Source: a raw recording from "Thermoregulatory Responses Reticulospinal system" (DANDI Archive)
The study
Larval zebrafish, head held and tail free, are imaged by two-photon microscopy while a laser warms them along a random, slowly varying temperature wave, to study how hindbrain and midbrain neurons encode temperature and swimming.

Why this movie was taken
One plane (16 of 30) of a stack aimed at reticulospinal cells in one 6-day-old fish (fish 03, mitfa -/-; elavl3:H2B-GCaMP6s +/-); other fish were filmed likewise. Not chosen for its content; it may be uneventful. Tail end up. Left: green is nuclear GCaMP6s, brightening slowly with calcium; magenta is a still image of Texas Red dextran in backfilled reticulospinal cells and axons, plus background speckle. Right: GCaMP6s rise above each pixel's 30th percentile, scaled by photon noise. 0 to 490.3 s, 168 frames about 2.9 s apart, each averaging 7 raw frames; 1.04 µm pixels. Temperature (6 s means) starts at 23.1 °C, reaches about 27 by 30 s, then varies between about 25 and 28.6: highs near 51, 237 and 429 s; lows near 87, 267, 366 and 477 s. Tail movements detected at 19, 20, 211 and 387 s; weak ones may be missed. No motion or bleaching correction was added; flicker is photon noise, and focus drift or movement can change which cells look bright.

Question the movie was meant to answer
Does activity of neurons in this plane change with temperature or tail movements, and if so where and when?

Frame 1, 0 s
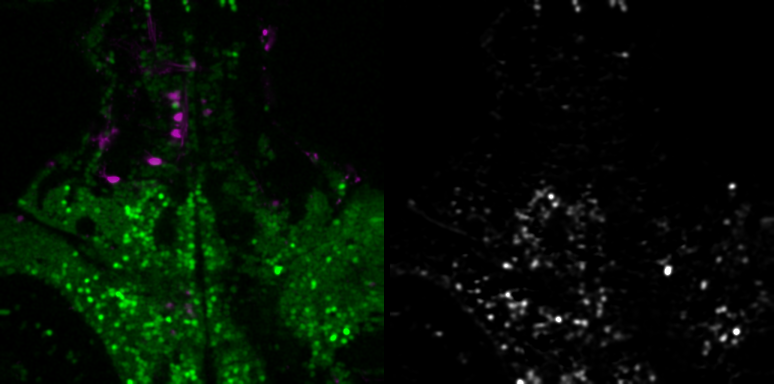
The system is a larval zebrafish's brainstem circuit linking temperature sensing to swimming. Reticulospinal neurons send axons down the spinal cord to drive and steer the tail, so Texas Red dextran taken up by those axons marks their cell bodies. Here it fills a short row of large neurons beside the hindbrain midline, mostly on one side, suggesting an incomplete backfill or tilted plane. Fainter dextran-filled profiles lie farther rostrally near the midline, possibly midbrain nMLF cells. Around them, neurons carry GCaMP6s in their nuclei, densely in the rostral tissue and sparsely caudally.

In other larval zebrafish work, heat signals from sensory ganglia reach hindbrain neurons that encode temperature level or its change, and these shape swim output. The laser is about to test whether neurons here do so. Nuclear calcium lags and smooths spiking, so brief bursts will appear as slow signals.

The fish is near 23 °C, before the warming and any detected tail movement. Scattered rostral nuclei on both sides already exceed their own low baseline, while the caudal hindbrain is mostly quiet. This is probably ongoing activity, although initial brightness before bleaching could contribute; it cannot yet be called a heat response.

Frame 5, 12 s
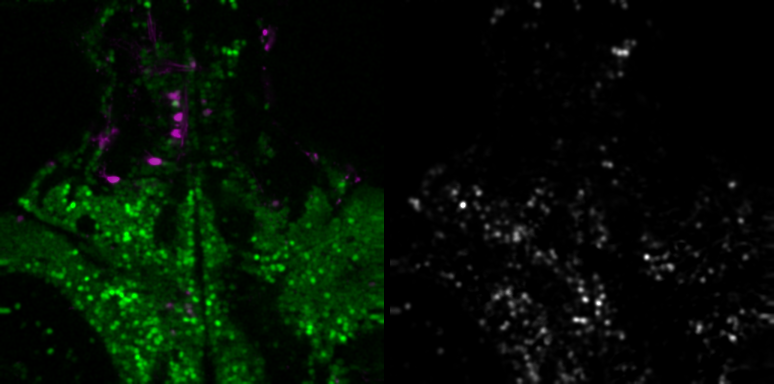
The fish is in the first seconds of warming, and a different set of neurons now carries raised nuclear calcium. Several nuclei bright at 0 to 3 s have faded by 6 s. A small caudal hindbrain cluster, on the side opposite the main dextran-filled row, appears at 6 s and is clear at 12 s. Nuclei near the rostral midline also stand out from 6 s, and a lateral group beside the hindbrain on the dextran-row side joins by 9 to 12 s.

These changes precede the first detected tail movement, so sensory or spontaneous drive is possible. However, much of the exchange happens within one frame interval and across the whole plane, quicker and more synchronous than slow nuclear GCaMP6s would normally allow. Heating probably expanded or shifted the tissue slightly, bringing other nuclei into focus. The lateral group's later gain is less easily explained by that one step, but still needs a repeat. The dextran-filled reticulospinal neurons show no clear rise.

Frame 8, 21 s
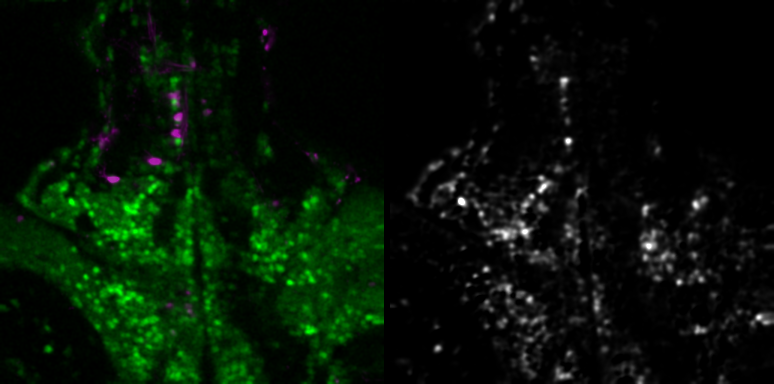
The fish makes its first detected swim at 19 to 20 s, and a column of neurons along the dextran-filled reticulospinal row lights at 21 s, where there was almost nothing through 18 s. One signal overlaps the middle filled cell, which brightens by more than half, clearly more than its surround. Others lie just beyond the row's rostral and caudal ends. Recruitment of reticulospinal neurons and their neighbours would fit a swim. However, nuclei smear across the plane and the tissue jumps by 1 to 2 µm against the static dextran image, so each match is approximate. Only slow decay once the fish is still would support real calcium entry.

Before the swim, the caudal cluster opposite the dextran row fades from 12 to 18 s and the rostral midline nuclei dim, while warming continues. They therefore do not simply follow temperature level; a transient response or focus drift remains possible. A far-rostral cluster on the row's side does the reverse, brightening by about 15 s and holding to 18 s, so warming could drive it. Some lateral nuclei there also stay raised.

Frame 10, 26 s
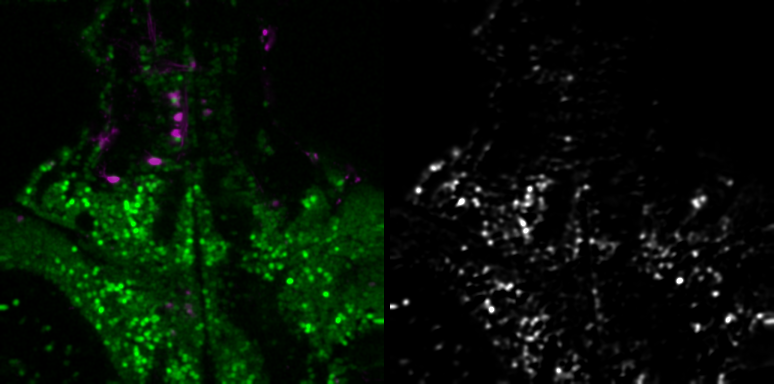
The fish is no longer detectably swimming, and the column along the dextran-filled reticulospinal cells fades over several seconds, as calcium leaving nuclei would. The middle filled cell is as bright at 23 s as at 21 s, the nucleus at the row's rostral end peaks at 23 s, and both are clearly weaker by 26 s. The swim has carried the tissue nearly 3 µm toward the tail, where it remains while they fade, so this displacement alone does not explain the signal. Brief recruitment beside the filled cells, and perhaps within one, is now more likely, although a passing change of focus cannot be excluded.

As the tissue settles, the smear resolves into discrete nuclei. A compact group just rostral to the dextran row on its own side, the lateral rim there, and one nucleus on the opposite side all hold from 23 to 26 s, while a patch on that opposite side fades. Sustained calcium from heat or the swim is plausible in the holders. However, many changed together at 23 s, so a slightly different resting plane fits too, and warming towards 27 °C overlaps the swim.

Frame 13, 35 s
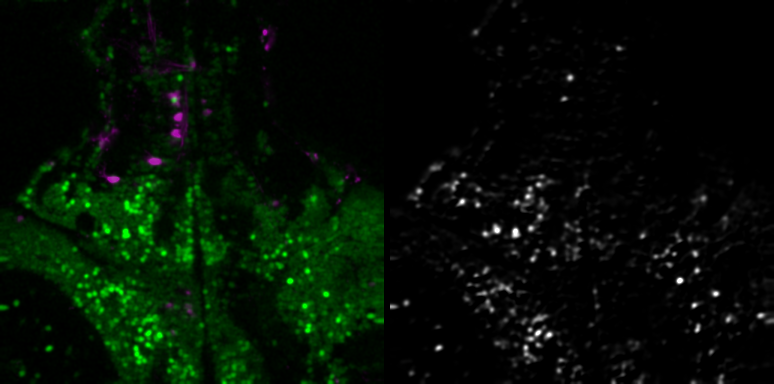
As warming levels off near 27 °C, a few neurons show a convincing calcium rise. Just rostral to the dextran row, on its side, two neighbouring nuclei climb from 26 to 35 s and are among the brightest in the plane by 32 s. Nearby nuclei keep their positions and similar brightness over that step, so local calcium entry fits better than a whole-plane shift, though a small local displacement remains possible. The climb starts within about 9 s of the swim, so heat, spontaneous drive and a slow swim-linked response all remain possible.

The lateral rim on that side and the patch opposite fade gradually, as decaying calcium or slow resettling would, while the single opposite nucleus holds.

Just caudal to the dextran row, one nucleus that first lit at the swim is brightest at 32 s and persists, which fits slow swim-linked calcium. A weaker signal overlaps the caudal-most filled cell, but it lies nearer that cell's rostral edge than its centre, and the static dextran image prevents assigning it to that neuron.

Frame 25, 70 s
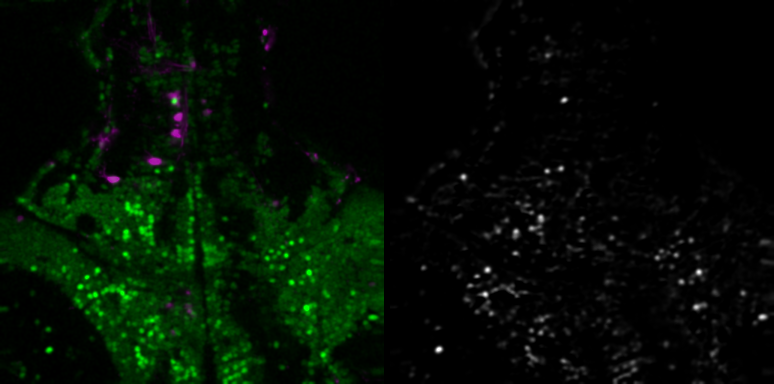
The two neighbouring nuclei rostral to the dextran row carry a calcium rise lasting about half a minute. They peak near 41 s, have lost only a little by 53 s, and fall to about half by the mid or late 60s, keeping their place and shape. Temperature stays on a plateau near 27 °C through most of this and drops only at the end, so sustained heat drive, a slow swim-linked response or spontaneous activity could all explain them. The far-rostral cluster on the row's side follows the same course, raised along the plateau and fading from about 60 to 73 s. In the caudal hindbrain, opposite the row, a close pair of nuclei flares at 41 s and is much weaker by 50 s, a pace that fits a brief burst.

From about 59 s, as the fish cools, the tissue also seems to drift through the plane: lateral nuclei give way to neuropil and a banded pattern of nuclei emerges near the rostral midline. Many late gains and losses are thus ambiguous.

The signal overlapping the caudal-most dextran-filled neuron dims, then returns at 65 to 70 s without a detected swim. It moves with the tissue and lies at that cell's rostral edge, so drift or a neighbouring neuron could produce it.

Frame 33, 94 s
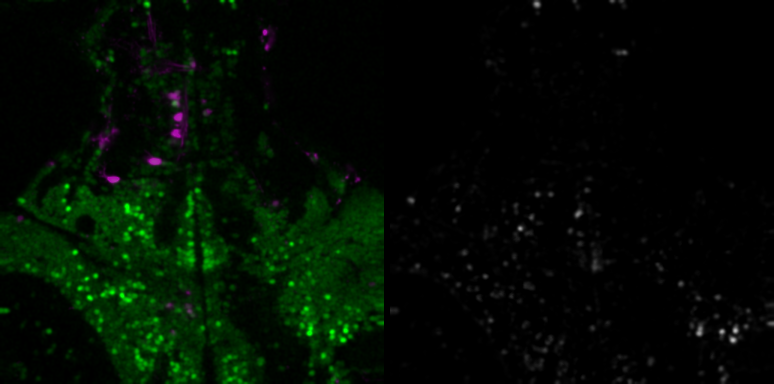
As cooling reaches its low near 87 s and warming resumes, a group of rostral neurons on the side opposite the dextran row may be raising nuclear calcium. They are faint at 85 s, clear at 91 s and still bright at 94 s. Some neighbouring nuclei keep their places, which favours local activity, perhaps a response to the turn from cooling to warming. One turn cannot establish that, and continuing drift could also bring them in, since nuclei medial to the group give way to neuropil.

Just rostral to the dextran row, on its side, one nucleus behaves differently. It brightens from about 79 s, peaks at 88 to 91 s and is already falling at 94 s, while close neighbours change little. Drive from the cooling phase is possible.

The signal overlapping the caudal-most dextran-filled cell fades steadily from 76 to 94 s. Much of the rostral tissue dims at the same time, so a plane shift explains it at least as well as calcium clearing from a nucleus.

A small caudal cluster opposite the row flares at 91 s and is already weaker at 94 s. With no swim detected, none of these changes has a clear motor cause.

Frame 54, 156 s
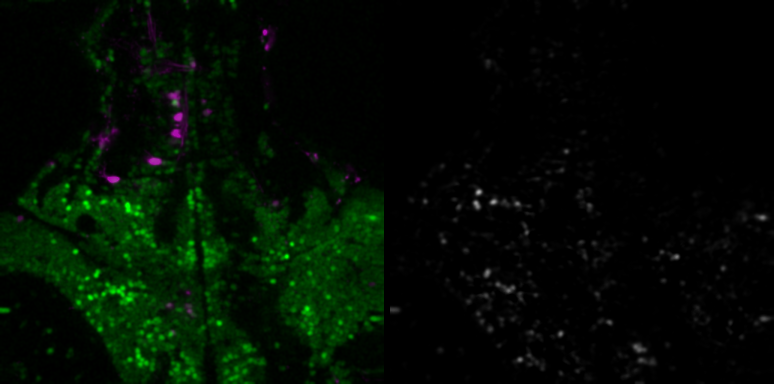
The rostral neurons opposite the dextran row carry raised nuclear calcium for about half a minute. They stay bright through 115 s, fade at 123 s and are mostly gone by 135 s. That duration makes a flicker unlikely and fits slow, sustained activity, perhaps set off by the turn to warming. But other nuclei nearer the hindbrain brighten on that side by 135 s, while the midline cells that rise at 106 to 123 s fade and thin arcs replace spots across the plane. Together these point to renewed drift, so loss of the group need not mean its firing stopped.

The caudal cluster opposite the row is not a single flare, as noted at 94 s: it recurs several times, is bright at 115 s and is gone by 123 s. The caudal-most dextran-filled cell gives only weak, isolated signals, for instance near 106, 135 and 153 s, which weakens its candidacy.

At 150 s a few lateral nuclei just rostral to the row light abruptly. They peak at 153 s and are already dimmer at 156 s, while many neighbours hold position, so a brief local calcium burst is likely. No swim was detected to explain any of this.

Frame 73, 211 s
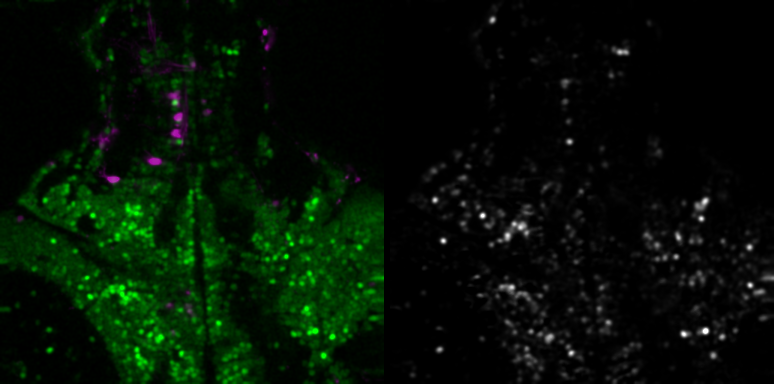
The fish makes its second detected swim at 211 s, and the GCaMP6s column along the dextran-filled reticulospinal cells reappears. The nuclei just beyond the row's two ends and the middle filled cell all brighten again, as they did at the first swim. This time the tissue shifts sideways by well under 1 µm, and nuclei gaining signal far outnumber those losing it. Swim-linked calcium therefore fits better than head displacement, though a small change in depth is not excluded. Rostral hindbrain neurons on both sides brighten in the same frame.

Before the swim, rostral neurons opposite the dextran row show good candidate calcium events. A medial group is bright at 164 s, faint by 182 s and back in nearly the same places at 194 s. A more lateral neighbour lights at 188 s and holds to the swim. No swim was detected then, so thermal or spontaneous drive is possible.

On the row's side, the lateral rise seen at 153 s is largely gone by 164 s, but a neighbour flashes at 167 s. The nucleus that brightened near the 87 s low does so again at 173 to 179 s, at another dip in temperature. The signal at the caudal-most filled cell comes and goes with bright tissue at the caudal edge, favouring plane shifts over firing.

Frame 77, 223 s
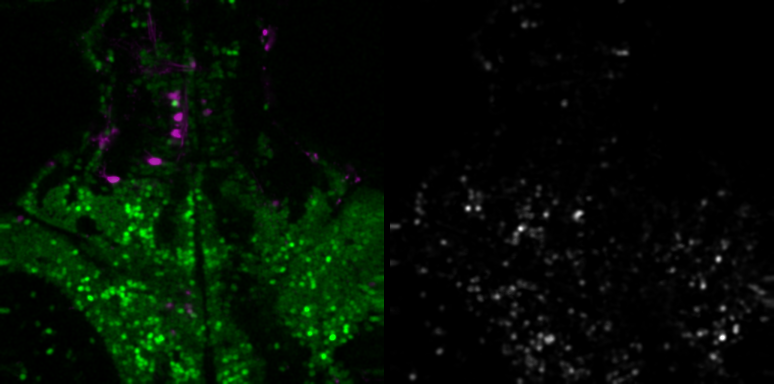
The neurons lit at the second swim now fade over several seconds in place, which fits swim-linked calcium clearing from nuclei. Along the dextran-filled reticulospinal cells, the column is still strong at 214 s, has about a third of its gain at 217 s and is gone by 223 s, a pace like that after the first swim. Rostral hindbrain nuclei clear more slowly, still keeping much of their gain at 223 s. Opposite the row, a lateral rostral cluster and a more rostral pair dim stepwise in place. The tissue moves less than 1 µm meanwhile. The caudal pair opposite disappears at 217 s and returns by 220 to 223 s, so some change of plane remains.

A different cell group just beside the rostral midline, on the row's side, starts to brighten at the swim and keeps rising to 223 s. It may combine swim-linked input with heat drive as the fish approaches its 237 s temperature high. The far-rostral cluster on that side, raised during the first warm plateau, is raised again. Two lateral nuclei on that side flare by 217 s, then weaken.

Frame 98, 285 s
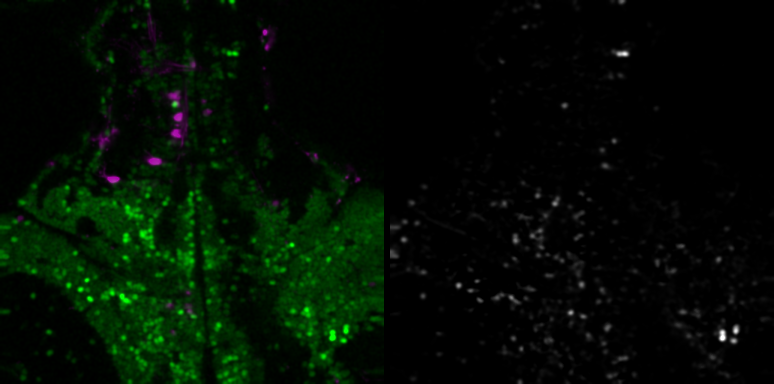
From 247 to 255 s, rostral hindbrain neurons brighten widely without a detected swim. Many are the nuclei that lit at the 211 s swim, gains outnumber losses and the tissue hardly shifts, so real activity fits. A weak swim may have been missed, but the column along the dextran-filled reticulospinal cells does not return.

Just rostral to the dextran row, on its side, a few neighbouring neurons then show a rise as the fish nears its 267 s temperature low. The main nucleus is dark at 252 s, lights at 258 s, peaks at 261 to 267 s and is half gone by 273 s, while close neighbours hold steady. The same nucleus brightened near the lows at about 88 and 177 s, so this is its third rise with cooling. A plane shift linked to temperature could contribute.

Far rostrally, opposite the row, a compact cluster strengthens by 252 s and stays bright to 285 s, through cooling and rewarming, so its activity, if real, does not simply follow temperature. The far-rostral cluster on the row's side instead stays raised through the 237 s high and fades by 264 s. The midline group suspected of heat drive at 223 s dims by 235 s and only partly recovers.

The caudal pair opposite still appears and disappears, and thin arcs replace many nuclei.

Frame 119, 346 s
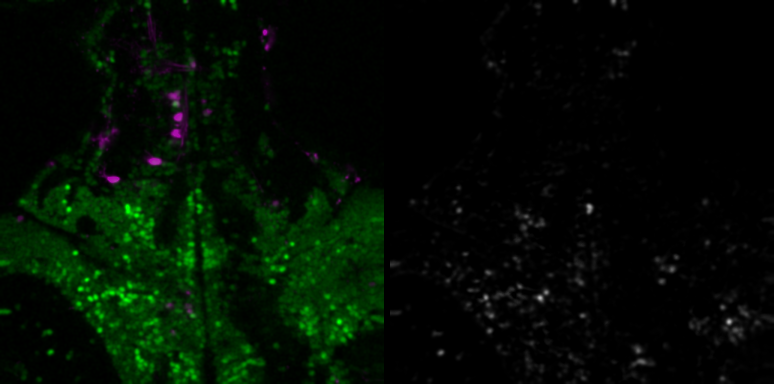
The compact far-rostral cluster opposite the dextran row may reflect long-lasting activity, with its brightest nuclei staying elevated until 335 s. Its nuclei change separately while keeping their places: several dim from 294 to 305 s, a neighbour just caudal shines at 317 s, and by 335 s that neighbour has gone but the cluster is still bright. Individual firing fits this. However, the cluster's slow changes largely parallel changes across distant tissue, so a slight plane shift is a serious alternative. Its brightness spans earlier rewarming and later cooling toward the 366 s low and does not simply track temperature.

By 346 s a looser group of nuclei replaces the cluster. A more medial group lit at 305 s and lost by 317 s reappears in nearly the same places, and the caudal pair breaks up into scattered nuclei. Such a joint return favours a recurring plane shift, so the cluster's loss need not mean silence. A midline spot is bright from about 341 s.

The caudal-most filled cell's signal fades by 294 s and returns only weakly around 305 to 320 s. No swim was detected.

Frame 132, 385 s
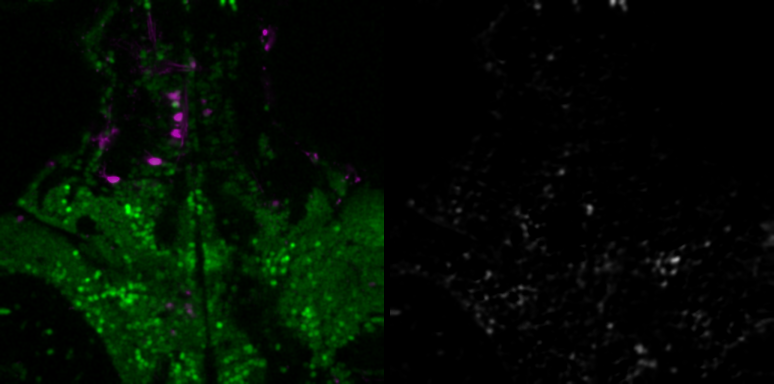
Just rostral to the dextran row, on its side, a few neighbouring neurons again brighten as the fish nears its 366 s temperature low. The main nucleus is dark at 349 s, rising at 352 s, among the brightest in the plane at 358 s, weaker in the same place by 367 s and mostly gone by 376 s. The compact group next to it stays visible throughout, so calcium entry and clearance fit better than displacement. This is the same nucleus that rose near 88, 177 and 264 s. It fades while the water stays near 25.2 °C, so it would signal the fall in temperature more than cold itself. The plane also shifts with temperature, which tempers this reading.

Elsewhere the plane seems to shift and return: the midline spot seen at 346 s gives way to neighbouring nuclei by 352 s, then reappears in place from 361 s and lasts to 385 s. The far-rostral group opposite likewise breaks up at 352 s. By 385 s a medial cluster on that side stands out as rewarming proceeds, but its sudden rearrangement suggests displacement at least as much as heat. The dextran-filled neurons show only a faint signal near the caudal-most cell.

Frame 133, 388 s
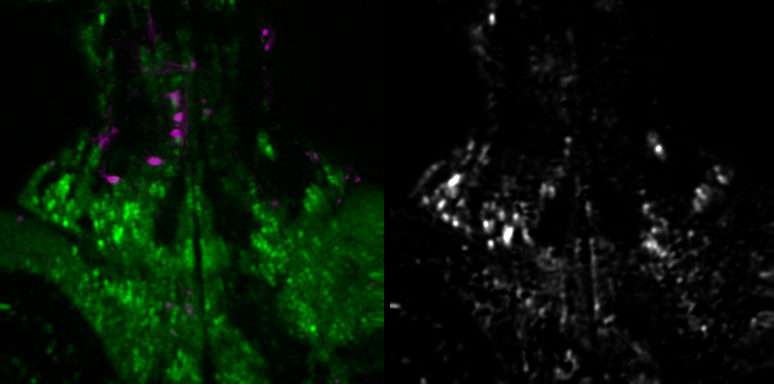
The fish makes its third detected swim at 387 s, and head displacement shapes much of what the plane shows just afterwards. The tissue has moved about 2.5 µm toward the tail, nuclei on both sides stretch along the body axis, and signal lines the walls of the midline cleft, where a calcium rise in nuclei would not draw long edges. The caudal pair opposite the dextran row vanishes in the same step, as does the rostral midline spot.

Real swim-linked activity is probably present too. Just rostral to the row, on its side, several nuclei become the brightest in the plane, along with the lateral rim there and smaller lateral groups opposite. Motor or sensory-feedback input could recruit such bilateral neurons, but only slow decay in place would support it.

The column along the dextran-filled reticulospinal cells begins to return, though blurred: the nuclei beyond the row's two ends and the middle filled cell are brighter than at 385 s. These are the same sites that lit at both earlier swims, which strengthens the motor-recruitment reading.

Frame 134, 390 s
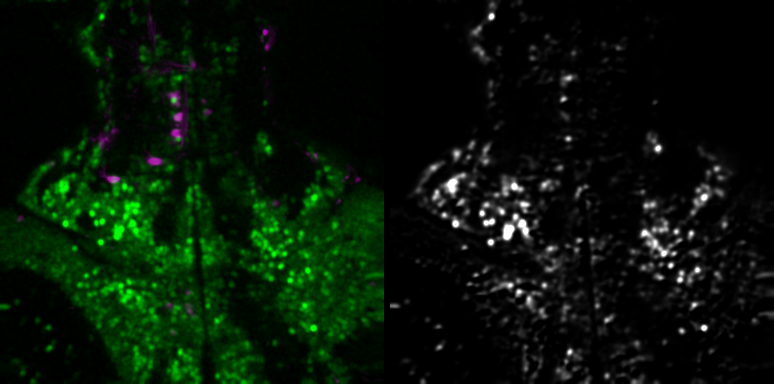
Neurons on both sides of the rostral hindbrain now carry more nuclear calcium signal than just after the 387 s swim, a delay that fits slow GCaMP6s filling after a motor or feedback burst. Just rostral to the dextran row, on its side, the brightest nuclei hold their places and close neighbours join them. The lateral rim there also stays bright, and opposite the row a string of nuclei persists while others appear around it.

Displacement still competes. The stretched nuclei have become round and the long edges along the midline cleft have largely gone, so the head has probably come nearly to rest. Sharper focus alone would make nuclei stand out, and a new resting plane would add others across the field. However, gains outnumber losses by area nearly ten to one, which a plane change alone would not readily give.

The column along the dextran-filled reticulospinal cells is now at full strength. The middle filled cell reaches nearly twice its pre-swim signal, and the nuclei just beyond the row's ends brighten further. Matching sites at all three swims make swim-linked recruitment there likely; decay in place should help decide.

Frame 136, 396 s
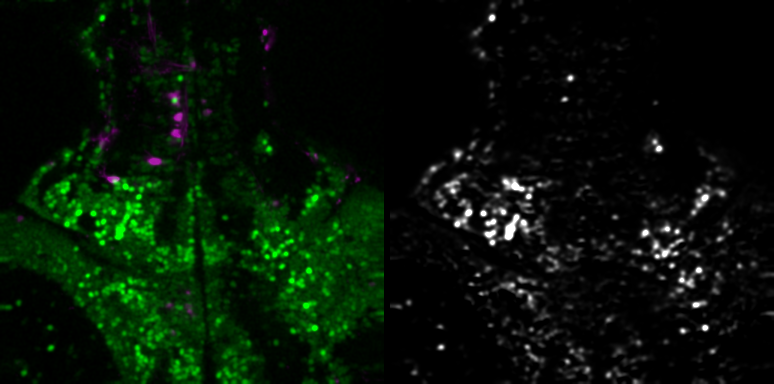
The neurons just rostral to the dextran row, on its side, keep their nuclear calcium high about 9 s after the swim. The brightest close group fills out at 393 s and holds its place at 396 s, and a more medial group beside the row also strengthens at 393 s and stays. Gain over several seconds in fixed positions fits slow GCaMP6s filling better than the swim's displacement itself. But the fish is rewarming toward its 429 s high, so heat could sustain these cells as well as motor or feedback input.

Some resettling continues: lateral nuclei on that side dim by 396 s, and the string opposite breaks into a partly different set of nuclei.

Along the dextran-filled reticulospinal cells the swim signal decays while the tissue stays displaced. The middle filled cell falls steeply at 393 s and is back near its resting level by 396 s, and the nucleus at the row's rostral end fades more slowly. The nucleus just caudal to the row keeps rising to 396 s, as it also did after the first swim. Brief activity of one filled cell and a few neighbours fits this, with no sign of broad reticulospinal recruitment. The caudal-most cell's signal is less telling, since similar spots have come and gone without swims.

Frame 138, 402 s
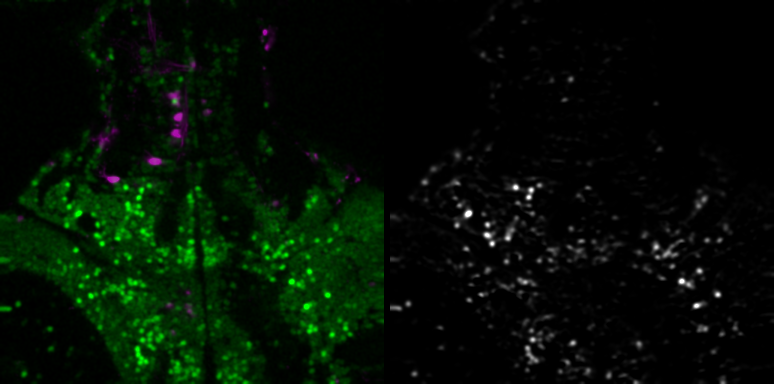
The neurons just rostral to the dextran row, on its side, are losing nuclear calcium signal about 12 to 15 s after the swim. The brightest close group dims in place at 399 s, then falls to a faint remnant at 402 s. The first step, with most neighbours fixed, fits slow GCaMP6s clearance after a swim-linked burst. The decline runs against rewarming, so the heat support suggested at 396 s looks less likely, at least as a simple response to temperature level.

The second step is probably partly displacement, since signal drops across both sides as the tissue slides back by about half a micrometre. Three nuclei in the medial group remain bright, as does one beside the round dark gap, perhaps a vessel, among the lateral nuclei on the row's side. These cells may hold calcium longer, while a far-rostral group on that side emerges again. That group was also raised during the first warm plateau and around the 237 s high, so warmth could drive it.

The nucleus just caudal to the row and the signal at the caudal-most filled cell last to 399 s and are clearly weaker by 402 s, with the lateral pair opposite already fading by 399 s. Any reticulospinal activity with this swim was therefore brief.

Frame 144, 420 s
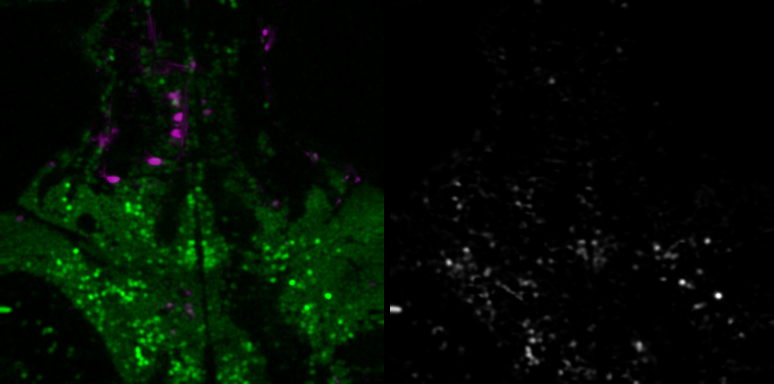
Just rostral to the dextran row, on its side, the neurons still holding calcium at 402 s now clear it. The nucleus beside the gap and the medial trio dim in place from 405 to 408 s and are faint by 420 s, about half a minute after the swim. One trio member briefly recovers at 414 to 417 s. Since the fish is still warming, they do not simply follow temperature.

Farther rostrally, two neurons near the midline probably fire in turn. One on the row's side peaks at 408 s and is gone by 414 s; one opposite rises at 411 s, peaks at 414 to 417 s and fades by 420 s. The plane shifts again, but lateral nuclei opposite look alike at 408 and 420 s while these two differ, favouring real calcium changes. Thermal or spontaneous drive is possible; no swim was detected.

The caudal-most filled cell's weak signal returns at 414 to 417 s with a different set of lateral nuclei, again suggesting displacement.

